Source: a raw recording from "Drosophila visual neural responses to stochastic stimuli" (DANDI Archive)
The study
The authors image neurons of the motion-detection circuit in the optic lobe of living fruit flies during visual stimulation. They alter ion channel expression in single cell types to ask how the timing of excitatory and inhibitory inputs relates to the speed tuning of motion detection. CT1 is an inhibitory amacrine cell that provides input to the direction-selective T4 cells.

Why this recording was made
It is one of many recordings in the collection, made to measure response dynamics of individual cell types. This is a female control fly with no manipulation listed (CT1_GC6f); other flies in the set carry RNAi against the calcium channel cacophony in CT1. One panel: two-photon fluorescence (930 nm) of GCaMP6f in CT1, brighter when calcium rises. The clip runs 0 to 59.69 s, an excerpt of raw frames 3983-4762 of 11577, with 4 averaged per frame (about 0.31 s per frame, assuming 13 Hz; the series header says 3 Hz). Light smoothing, fixed contrast; frames appear already motion-corrected, so jumps or black margins may occur. No bleaching correction by the preparers. Scale, orientation, brain layer and the stimulus shown during the clip are not recorded. Stripes or uniform flicker are probably stray stimulus light. The clip was not chosen for its content and may be uneventful.

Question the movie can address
Does fluorescence in CT1 change during the clip, and if so where, when and how uniformly?

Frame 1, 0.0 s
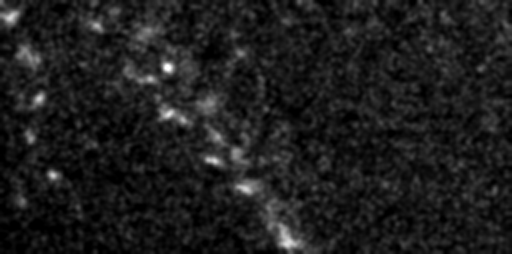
CT1 is a giant amacrine neuron: in the fly, a single cell spans each optic lobe and sends one small terminal into nearly every visual column, in medulla layer 10 and lobula layer 1. Other work shows that thin neurites isolate these terminals enough electrically for each to respond to light largely on its own, so one cell acts as hundreds of local units, responding to brightening in the medulla and to darkening in the lobula. There it inhibits the dendrites of T4 and T5, and the timing of this inhibition against excitation helps make them direction-selective. When a terminal depolarises, voltage-gated channels such as cacophony admit calcium, which GCaMP6f reports and which should drive GABA release. This control fly keeps its normal channels, giving a baseline for the cacophony knockdowns.

Here CT1 shows a broken oblique chain of bright swellings, probably columnar terminals cut by the optical plane, and a second, sparser row to one side. The two rows could be separate layers, but the layer is not recorded. The terminals differ in brightness, with one compact spot brightest. A single frame cannot separate higher calcium from more indicator, more membrane or better focus, so whether any terminal is active remains open.

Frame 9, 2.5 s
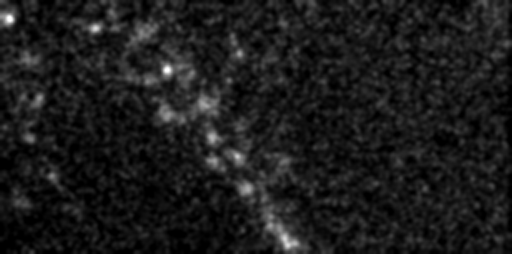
CT1 shows no clear calcium response in these 2.5 s: neither the main chain nor the sparser row brightens or dims together, and no signal travels from one terminal to the next. The same swellings persist, so their unequal brightness probably reflects mainly how much membrane and indicator each holds in the optical plane, plus any steady resting calcium.

The brightest compact spot weakens within the first second and is strong again by 2.5 s, while the diffuse patch beside it becomes easier to see and then fades somewhat. Independent calcium changes in neighbouring terminals could do this, since GCaMP6f can follow changes over a few hundred milliseconds. But other swellings flicker as much between frames, so photon noise or a slight focus shift explains it equally well. Small graded signals could be hidden in that flicker, so the terminals cannot be called silent; a repeated or sustained change would be needed to show activity.

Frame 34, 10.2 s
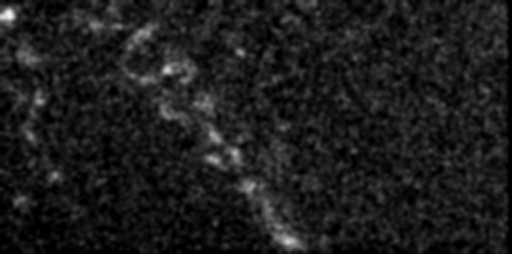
CT1 shows no coordinated calcium rise through 10.2 s, and no signal spreads along the neuron. The compact spot that was strong at 2.5 s keeps fluctuating: it dims by 3.7 s, is strong again around 5.2 to 5.5 s and 6.8 to 7.1 s, and is moderate from about 8 s. One terminal's calcium could rise and relax repeatedly, but its brightness often moves opposite to the patch beside it, which fits a changing focus better.

From 9.5 s the main chain pales slightly as a whole, to its lowest level so far at 10.2 s, roughly a tenth below its average, while the sparser row does not. A shared calcium fall is possible, but shape changes at the same time. By 10.2 s CT1 shows a thin arc beside the upper chain, faintly traceable earlier, and a hooked process next to the compact spot. Calcium entry should brighten existing membrane rather than redraw it, and neurites do not remodel this fast, so the optical plane has probably shifted slightly, as the new dark margin also suggests. The arc is probably a fine CT1 neurite linking swellings, so some spots may be parts of one branch rather than separate terminals.

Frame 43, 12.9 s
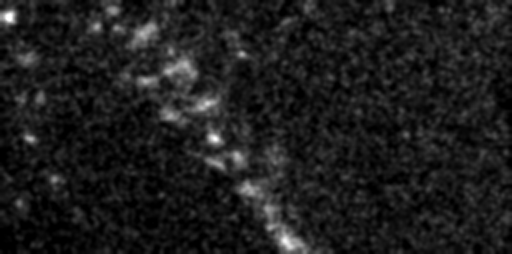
CT1's main chain gains signal together here, modestly. It stays pale on average until 11.7 s, then by 12.9 s rises about a quarter, to somewhat above its earlier level. The midway terminal is the most striking: dim at 10.5 s, compact and bright at 11.7 s, weaker and elongated at 12.0 s, and brightest at 12.9 s. Other swellings share the gain: its lower neighbour roughly doubles between 11.7 and 12.0 s, and the upper cluster, the terminal below it and the lower end are all brighter by 12.9 s. The sparser row does not follow. A common visual drive to neighbouring columns could produce this.

But the rise is uneven from frame to frame, swellings change outline with brightness, and the low period coincides with a lateral movement of the brain. Recovery of focus after that movement explains the gain at least as well as calcium entry.

The fine arc beside the upper chain is gone by 10.5 s, while the swellings at its ends persist. A neurite cannot retract that quickly, so it probably left focus or sank into the noise. This makes the idea that it links swellings more tentative, although thin bridges between other swellings show briefly at 12.0 s.

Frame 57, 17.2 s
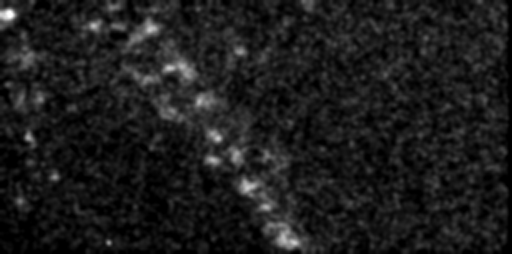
CT1's modest shared gain does not develop into a clear response. The main chain is still raised at 13.2 s, then settles over the next few seconds to near its average by 17.2 s. The midway terminal follows unevenly: it is weaker by 13.5 s, partly recovers by 15.7 s, fades at 16.6 s and is moderate at 17.2 s. GCaMP6f could report a small calcium rise that relaxes like this, but so small a change, arising just after a movement, may equally be focus returning and drifting.

The next terminal up the chain is elongated at 12.9 s, compact and brighter at 14.5 and 15.1 s, then diffuse again at 15.7 s. Over the same period, the swelling above it separates into a compact spot and a paler neighbour, then partly rejoins. Several swellings changing outline together and partly changing back suggests the brain moves slightly through the optical plane, probably by pulsation or muscle activity, exposing different parts of the same terminals. Real calcium changes could be mixed in, but fluorescence from this single plane cannot separate them.

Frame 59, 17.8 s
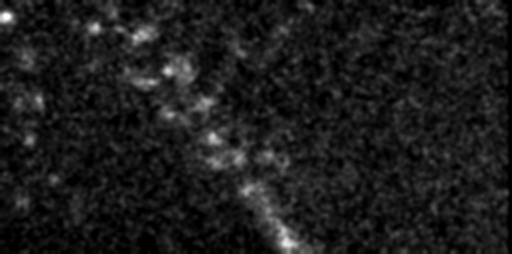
CT1 shows no coordinated calcium response over this half second, but its lower chain now looks joined up. The swellings there are separate at 17.2 s, partly bridged at 17.5 s and merged into one oblique streak by 17.8 s. Calcium entering along a connecting neurite could fill the gaps, but the swellings themselves do not brighten together, and the uppermost pales as the gaps fill. The optical plane has more likely moved onto membrane between them, or brain movement has smeared them within the averaged frame.

Beside the upper chain, an isolated spot becomes the end of a thin curved process at 17.5 s, which is faint again by 17.8 s. Such quick appearance and loss fits a fine neurite crossing the focal plane, and suggests that this spot, at least, is part of a branch rather than a separate terminal. The midway terminal briefly gains a tail too, while the cluster above redistributes into one compact spot and a paler patch, again favouring movement over calcium.

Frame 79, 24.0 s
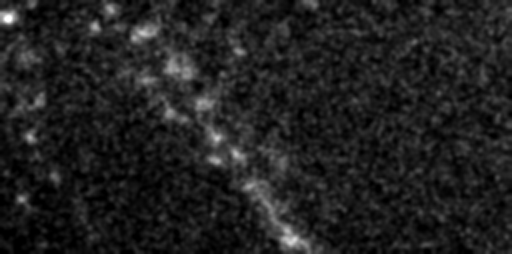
CT1 still gives no coordinated calcium response through 24.0 s. The two rows do not rise or fall together, and the terminal at the lower end of the main chain stays bright throughout, so there is no sign of a shared drive.

A slower change appears midway. The midway terminal outshone its lower neighbour for most of the preceding seconds, but from 19.4 to 23.1 s the neighbour holds more signal in every frame, and the two are near equal at 24.0 s. A lasting rise of calcium in one terminal is possible, but a slow drift in depth toward it is simpler.

The lower chain breaks into beads at 18.8 and 20.0 s, then rejoins by 23.1 s and is a thin, nearly continuous line at 24.0 s. Its return along the same path makes a real neurite linking these swellings more likely than movement smear. The optical plane probably drifts on and off it, since its swellings do not brighten as it reappears.

In the upper cluster, the compact spot is distinct until 20.0 s, blurs into its paler neighbour by 20.9 s, partly re-emerges at 21.8 s and is lost in a broad patch by 24.0 s. Falling calcium in one terminal could contribute, but the changing outline again favours a shift in depth.

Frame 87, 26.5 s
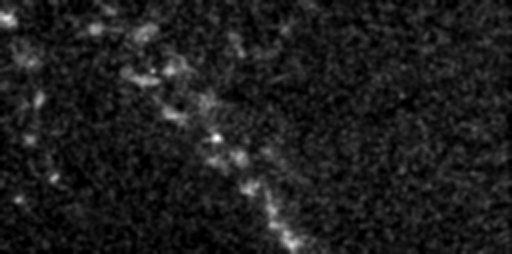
CT1 still shows no coordinated calcium response through 26.5 s. From 24.0 to 26.2 s, the upper cluster remains a broad patch with uneven texture. Within the last frame step it shrinks to a compact spot beside a paler remnant and the next terminal down pales, while two swellings flanking the upper chain become longer and sharper. Local calcium could rise in some terminals as it falls in others, but a simultaneous change in outline at several sites more likely means the optical plane has jumped to another depth. The flanking swellings may then be short neurite segments rather than round terminals.

The midway terminal is compact and bright at 24.3 s, dimmer at 24.9 and 25.2 s, bright at 25.5 s and brightest at 26.5 s. These repeated peaks keep local calcium activity possible, but the last coincides with the apparent depth change. The lower chain again breaks into beads and partly rejoins along the same path, supporting a real neurite there.

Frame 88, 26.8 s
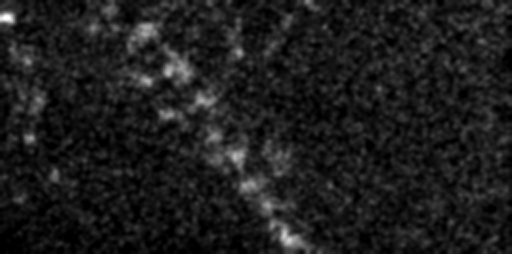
CT1 shows no coordinated calcium response in this single step; most of what appeared at 26.5 s reverses. The midway terminal falls from its compact peak to a pale, diffuse patch, the two flanking swellings shorten and soften, and the upper cluster's paler neighbour fills out again beside the compact spot. The next terminal down, which had paled, regains brightness with a branched outline. GCaMP6f could lose much of a brief signal in about 0.3 s, but falling calcium would not shorten neighbouring processes or restore patches elsewhere. The optical plane has more likely returned towards its earlier depth, which supports the jump suggested in the last note and weakens the midway terminal's peak as evidence of activity.

Several swellings in the sparser row dim together, but one holds and the main chain shows gains as well as losses, so a shared calcium fall is unlikely. The lower chain stays partly joined along its usual path.

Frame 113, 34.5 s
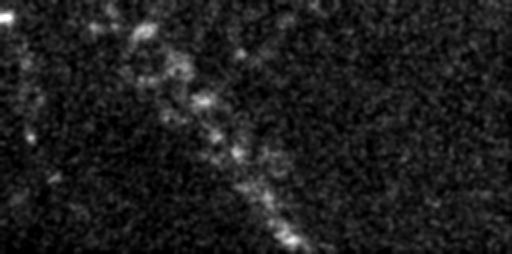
CT1 still shows no coordinated calcium response through 34.5 s: both rows persist without a shared rise or fall, and the terminal at the lower end stays bright.

The clearest changes are in the midway terminal and its neighbour just below, which holds more signal in almost every frame. At 30.8 s the midway terminal briefly sharpens to a bright spot while the neighbour pales; by 32.0 s it has nearly vanished and the neighbour is bright again. By 34.5 s both are visible. Electrically separate terminals could do this, so local calcium remains possible. But the midway terminal is a streak reaching toward its neighbour at 29.2 s, so a tilting optical plane sampling linked membrane is at least as likely.

The upper cluster loses its compact spots after 28.0 s and looks like a pale ring at 33.2 and 34.5 s. CT1 membrane may wrap an unlabelled process or organelle there, though noise could also leave a dark centre. The next terminal down looks more compact from 32.0 s, but its total signal does not rise for most of this time, so sharper focus explains it without calcium entry.

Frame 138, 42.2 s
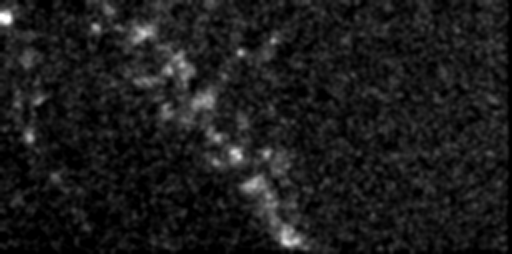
CT1 still shows no coordinated calcium response through 42.2 s: neither row rises or falls as a whole, and the terminal at the lower end stays bright. The terminal below the upper cluster is compact until 38.2 s and broader and paler at its centre from 39.7 s, yet its total signal holds, a little above its level half a minute ago. That fits membrane moving gradually into focus better than a calcium transient.

The midway terminal's lower neighbour again holds more signal most of the time. It is clearly brighter at 35.7 and 42.2 s, while the midway terminal is the sharper spot at 40.9 s. Independent calcium signals in separate terminals could do this, but the neighbour also becomes a streak, then a hook, then a compact spot, so a shifting optical plane remains likelier.

Beside the upper chain, a thin process is visible in many frames from 35.7 s and has gained signal gradually, probably a neurite drifting slowly into focus. The pale ring does not hold its outline, which weakens my suggestion that CT1 membrane wraps something there.

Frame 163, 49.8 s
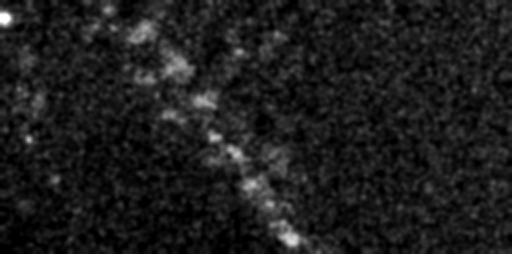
CT1 still shows no coordinated calcium response through 49.8 s: neither row brightens or dims as a whole, and the terminal at the lower end stays bright. A strong stimulus reaching many columns together would be expected to drive terminals in step, but weak or very local signals could still hide in the flicker.

The midway terminal is compact and brighter at 43.4 s, elongated at 44.6 s and compact again at 46.2 s, when it outshines its lower neighbour. The neighbour leads at 47.4 s, and the two are similar by 49.8 s. Without a steady rise or decay, this still favours a shifting optical plane over separate calcium events.

The isolated spot beside the upper chain again becomes the end of a thin process at 47.4 s, then looks like a spot again. This repeats what it did at 17.5 s, strengthening the case that it belongs to a fine branch. The lower chain goes from partly joined to beaded along its usual path.

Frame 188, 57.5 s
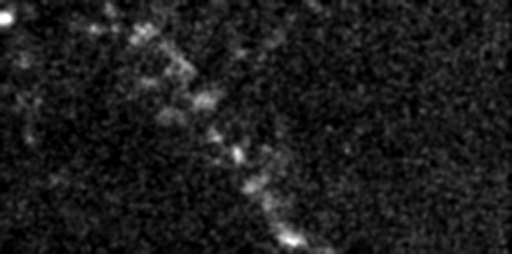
CT1 still shows no coordinated calcium response through 57.5 s: neither row rises or falls abruptly as a whole. The midway terminal nearly fades at 51.1 s and recovers by 52.3 s, briefly outshining its lower neighbour at 52.6 s; otherwise the neighbour is usually the brighter, as it has been since about 20 s. Slowly raised calcium in that one terminal could do this, but there is no clear onset or decay, and other sites have changed just as slowly in both directions. A gradual drift or tilt of the optical plane explains all of them together.

The upper cluster goes from a broad patch to a streak at 53.5 s, a curved outline at 55.1 s and an oblique band at 57.5 s with little net gain, again favouring movement. The isolated spot beside the upper chain regains a thin process at 52.3 and 56.3 s, further support for a branch. The lower chain rejoins along its usual path by 57.5 s. The sparser row's small spots continue the slow paling they have shown since the start, as several main-chain swellings have gained, so bleaching alone cannot be the cause.

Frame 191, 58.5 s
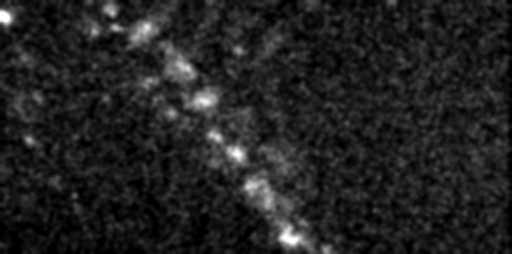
CT1 now shows its strongest shared gain so far, the best candidate for a calcium response. Between 57.8 and 58.2 s the main chain's summed signal jumps, and by 58.5 s it is roughly a quarter or more above its usual level, well beyond any earlier fluctuation. The upper cluster, the terminal below it, the midway terminal, its lower neighbour and the terminal at the lower end all gain; the lower end alone rises by about two fifths from 57.8 s. Mostly the existing pattern simply gets brighter, as expected when a common visual input depolarises neighbouring terminals and calcium enters each, and GCaMP6f could rise this fast.

The gain is selective. The sparser row's small spots and the thin process beside the upper chain show no matching rise, so a change in laser power or detection is unlikely. Stray light adds little: the background is slightly brighter at 58.5 s, but the chain gains far more. Movement is harder to exclude, because some outlines change: two lower swellings separate at 58.2 s and join into a hook by 58.5 s. The optical plane may have moved onto more of the chain. Calcium is a serious explanation here, but two frames cannot prove it.

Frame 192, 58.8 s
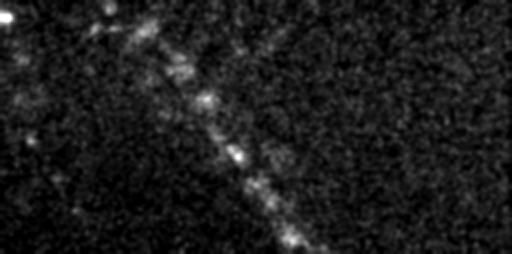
CT1's shared gain breaks off in this step. By 58.8 s the main chain as a whole is back near its usual level: the midway terminal has fallen to a pale, diffuse streak, the upper cluster and the terminal below it are dimmer, and the lower end loses about a third of its signal. The midway terminal's lower neighbour is the exception, staying well above its earlier brightness while becoming narrower and more elongated. Electrically separate terminals could recover at different rates, so calcium in that one may remain high.

A near-complete fall in 0.3 s is fast for GCaMP6f to report as calcium decay across a whole row, though a brief signal could lose much of its brightness in that time. The hook above the lower end also breaks into two beads, and losses are uneven, so the optical plane probably cuts less of the chain's membrane in this frame. That could hide a continuing calcium rise, or it could mean the previous gain was itself movement; this single step does not decide between them.

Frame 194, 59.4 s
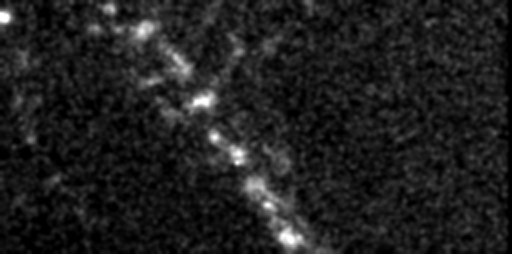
CT1's main chain brightens again, and more strongly, which strengthens the case for a shared calcium rise. Its summed signal recovers by 59.1 s and at 59.4 s is about a third or more above its usual level, the highest of the clip. The midway terminal recovers from a pale streak to a compact bright spot, the terminal below the upper cluster reaches its brightest, the lower end jumps by 59.1 s and stays bright, and the midway terminal's lower neighbour has remained raised since 58.2 s. Two strong gains within about a second, after nearly a minute without any of this size, look like the start of a response to a common input.

The response is not uniform. The compact spot in the upper cluster is no brighter than before, and the sparser row's small spots do not gain. Those swellings have been paling for the whole minute while the ones that gain most have been slowly brightening, so continuing drift in depth probably contributes. Outlines also sharpen: the upper cluster narrows to an oblique streak, a thin strand appears alongside the lower beads, and the fine branch beside the upper chain reaches toward the main chain. Calcium and refocusing are probably mixed here, and one plane cannot separate them.

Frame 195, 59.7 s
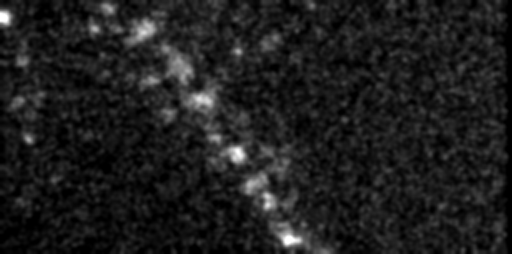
CT1's main chain loses part of its gain in this last step but ends the clip still raised, by roughly a sixth or more. The midway terminal falls back to a small pale bar and the terminal below the upper cluster softens, yet that terminal remains well above its usual level and the midway terminal's lower neighbour is about half again as bright as before 58 s. In that neighbour the rise has lasted 1.5 s, long enough for sustained calcium entry. Whether it would decay like a calcium signal is unknown, because the recording stops here.

Movement still contributes: the upper cluster broadens from a streak to a patch, the strand alongside the lower beads fades, and the fine branch beside the upper chain is again reduced to its end spot. Some spots in the sparser row brighten meanwhile and others pale.

For most of the minute CT1 shows no clear calcium response. The last 1.5 s differ, with a repeated, mainly shared rise that is probably at least partly calcium. Its cause cannot be assigned, since the stimulus is unknown and the optical plane shifts at the same time.

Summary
CT1 is a giant amacrine neuron with one terminal per column in medulla layer 10 and lobula layer 1, contacting T4 and T5 cells (PMC6338461). Other work shows that its terminals respond largely independently and inhibit these direction-selective cells. Depolarisation opens calcium channels, and GCaMP6f reports the calcium that should drive GABA release.

Here CT1 appears as a main chain of swellings, probably terminals, and a sparser row. From 0 to 57.8 s neither row shows a clear shared response; the largest shared change is a modest paling of the main chain near 10 s and recovery by 13 s, around a lateral movement of the brain. Individual swellings flicker, mostly through noise and shifting focus. Beneath this runs a slow change in both directions: the upper cluster's compact spot and the sparser row's small spots pale, while the midway terminal's lower neighbour, the terminal below the upper cluster and a thin process gain, probably as the optical plane drifts. From 58.2 s to the end the main chain brightens together by about a sixth to a third, with one break at 58.8 s.

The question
CT1 fluorescence does change. The clearest event is the main-chain rise from 58.2 to 59.7 s, larger than any earlier shared change. It peaks at 59.4 s and is still partly present when the clip ends. It is shared but not uniform: the terminal below the upper cluster, the midway terminal's neighbour and the lower chain gain most, the midway terminal comes and goes, and the compact spot and sparser row do not gain. Mostly the existing pattern brightens, and two other control recordings of this set show shared swings of similar size, so calcium is a likely contributor. It is not proven, because outlines shift too, the swellings gaining most were already drifting brighter, and the stimulus is unknown. Before 58 s, the lack of a clear response does not show that CT1 is silent.

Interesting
1. The main chain brightens twice within a second at the end, while the sparser row does not. If this is calcium, the rows may receive different drive, for example as different layers or parts of the visual field. Confidence in the rise is high, in calcium moderate, in a row difference low. The frames that follow in the same recording, aligned to the stimulus, would show whether it decays and repeats; cacophony knockdown would ask whether it needs that channel.

2. Over the minute the sparser row's small spots lose roughly a third of their signal and the compact spot a similar share, while the midway terminal's lower neighbour gains about half and overtakes it at about 20 s. Opposite trends rule out uniform bleaching as the sole cause. Regional changes in resting calcium are possible, but slow drift or tilt of the brain is likelier. Confidence in the trends is high, in their cause moderate. A calcium-independent red label in CT1, imaged in volume, would separate these.

3. A strand along the lower chain and a process ending at the isolated spot reappear along similar paths. They are probably neurites, perhaps the thin links that isolate terminals; confidence is moderate for neurites, low for that role. A high-resolution stack matched to a connectome, then calcium imaging across a link, would test both.

